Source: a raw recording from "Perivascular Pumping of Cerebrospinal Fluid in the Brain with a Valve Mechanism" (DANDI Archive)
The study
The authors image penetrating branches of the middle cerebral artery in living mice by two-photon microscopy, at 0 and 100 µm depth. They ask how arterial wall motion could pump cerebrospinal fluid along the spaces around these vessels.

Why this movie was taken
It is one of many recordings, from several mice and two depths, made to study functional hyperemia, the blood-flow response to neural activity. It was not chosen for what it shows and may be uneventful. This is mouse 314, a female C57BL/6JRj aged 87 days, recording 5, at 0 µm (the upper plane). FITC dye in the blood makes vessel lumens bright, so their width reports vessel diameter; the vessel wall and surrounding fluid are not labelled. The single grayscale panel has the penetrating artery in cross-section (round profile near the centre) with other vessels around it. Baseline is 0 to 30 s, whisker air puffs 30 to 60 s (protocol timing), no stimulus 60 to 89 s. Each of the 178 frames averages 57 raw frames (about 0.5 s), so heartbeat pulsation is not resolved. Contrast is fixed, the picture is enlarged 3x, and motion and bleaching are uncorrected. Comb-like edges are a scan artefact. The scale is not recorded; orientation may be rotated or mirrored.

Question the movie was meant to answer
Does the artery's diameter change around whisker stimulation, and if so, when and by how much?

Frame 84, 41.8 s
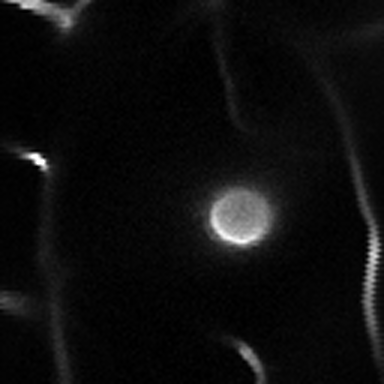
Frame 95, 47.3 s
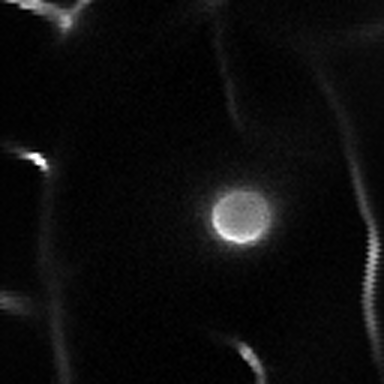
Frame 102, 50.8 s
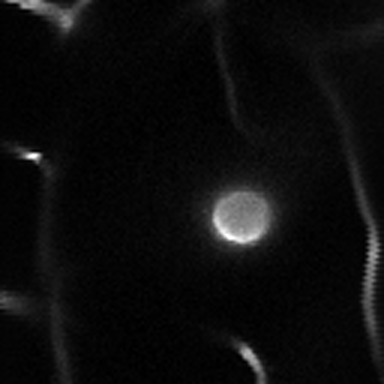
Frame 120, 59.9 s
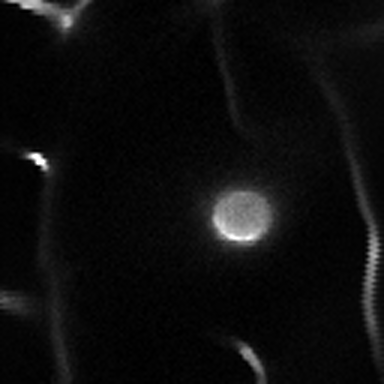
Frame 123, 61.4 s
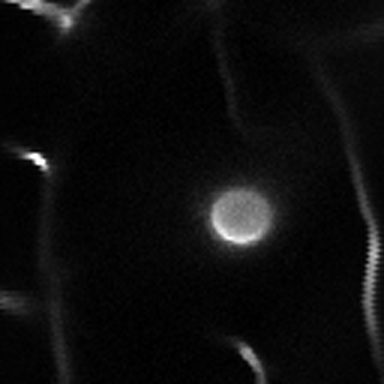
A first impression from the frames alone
Dilation is lopsided, and the same side moves each time. In both large pulses, the wall on the side with the stronger plasma rim moves out several times further than the opposite wall, which almost stays in place. The lumen centre therefore shifts with each pulse. Models of perivascular pumping often assume a concentric artery. If the fluid space is eccentric, or one wall is tethered to the tissue, dilation would squeeze mainly one side of it. An oblique cut or local tissue shift could also produce the asymmetry. The asymmetry is seen; the mechanical reading is inference.

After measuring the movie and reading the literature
Artery outline shifts sideways during large dilations
In three of four widenings of one mouse brain artery the outline also shifted to the same side of the picture, but a slanted vessel moving slightly through the imaging plane could look the same, so the cause is not known.

What cannot be tested comes first: whether the vessel is tilted, whether it moves along its axis, and where its wall and fluid space lie. The recording is one plane with dye in plasma only.

What is seen: this penetrating artery dilates slowly from about 24 s and then in three pulses near 34, 42 and 62 s. In three of these four dilations the outline also shifts left, beyond the largest shift in the quiet baseline, with two definitions of the edge. In the two large pulses the left wall travels 3.2 and 3.4 times as far as the right. The centre moves 0.7 and 1.5 px, only a quarter to a half of a raw pixel. A synthetic concentric dilation gives almost no false shift here, and surrounding vessels share almost no common sideways translation in those pulses.

Against the first reader: the slow dilation beginning before stimulation is slightly larger on the right, so the side is not fixed. The bright rim faces down, not left. At 34 s about half of the shift is tissue translation, and the right wall's inward motion then disappears on correction.

Repetition is partial. Of 14 dilations in six movies, 12 exceed their own baseline with one edge definition, 7 with both, and 6 after tissue correction, one of these with an unreliable correction. None of five events in the same mouse at 100 µm survives all checks, and neither event in mouse 309 passes both edges. Shift sizes in mouse 312 fall by about half when the edge definition changes.

The cause is inferred. I favour dilation plus displacement of the profile, most simply a slanted vessel moving slightly through the plane. The right vein brightens 13-17% in the three lopsided dilations and 0-2% in the other, which fits focal motion but also increased blood volume. An eccentric or tethered wall remains at about 30%: after 33 s the shift follows radius closely, and translation and smooth one-sided expansion look alike to first order.

Averaging 57 raw frames and threefold enlargement should not create a one-sided trend, though they hide heartbeat motion and make sub-pixel shifts look larger than they are; about 0.4% of pixels around the artery are clipped. Imaging a single plane could produce the effect.

The nearest paper opened, PMC7771676, puts rigid arterial translation at cardiac frequency into a flow model. Another, PMC7441569, registers to the vessel centre, which would hide this signal. What is left as new is a stimulus-period, dilation-linked shift in one penetrating artery, if it is real lateral motion. The source paper was not found.

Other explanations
- Eccentric fluid space or tethered wall, so one side truly expands more: about 30%. For: close coupling to radius after 33 s; 3 of 3 later events on one side, surviving tissue correction. Against: the early small dilation lacks it, but a tether engaging only at larger dilation is not excluded. Wall and fluid unlabelled.
- Field drift or local tissue shift: below 5% as sole cause at 42 and 62 s (x translation at most 0.14 px), but a large part at 34 s (0.72 of 1.33 px) and in the 100 µm movies. Tissue within 60 px of the artery centre was not measured, so local shift is not excluded.
- Edge-definition bias: below 5% in main. Important elsewhere: in other5 the shift falls from 3.06 to 1.26 and 4.11 to 2.25 px with the local-rim edge, in other4 from 0.92 to 0.33; synthetic bias in other4 is -0.36 px.
- Scan-phase artefact: unlikely; it acts along rows, whereas other3 and other5 shift vertically.

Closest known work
Nearest: PMC7771676 (opened, passages). It models arterial rigid motions, 'rotations or local translations', taken from a published movie (peak no more than 6 µm), and says their causes are poorly understood. Same: an artery translating as well as expanding. Left as new here: the shift accompanies slow dilation of a penetrating artery around whisker stimulation rather than the heartbeat, if it is real lateral motion.
- PMC7441569 (opened): penetrating arterioles dilating in awake mice; tissue moves radially 20-80% of wall motion; images registered to the vessel centre, which removes a centre shift; notes eccentric PVS.
- PMC6585017 (opened): PVS of penetrating arteries often eccentric; static geometry.
- PMC9107702 (opened): vasodilation model with a simple annulus; its asymmetry is in time.
- PMC6242982 (opened): passages read use diameter, not each wall.
- PMC9941497 (opened): lumen and endfoot diameters; cylinder model.
- PMC12567072 (opened): valve modelling, passages read do not treat this.

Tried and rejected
- Whole-field registration as the explanation of the 42 and 62 s pulses: too small.
- Rim brightness biasing the edge in main: second threshold and synthetic dilation agree with a real outline shift.
- Slow focus drift as sole driver: vein and feeder brightness alone explain 60% and 40% of shift variance, radius 82%; fast axial motion is not excluded.
- Rim side as predictor of direction: 60-70° off in main, fails in other4, other5 and other6.
- My own first claims, withdrawn after a check: shift without dilation in other2; a shift in every movie; inward right wall at 34 s as evidence of translation.
- Near-artery capillary motion: too faint to measure.
- Least-squares edge estimator: unstable in other3.
- Repeated frames: none (minimum difference 2.17, median 2.30).

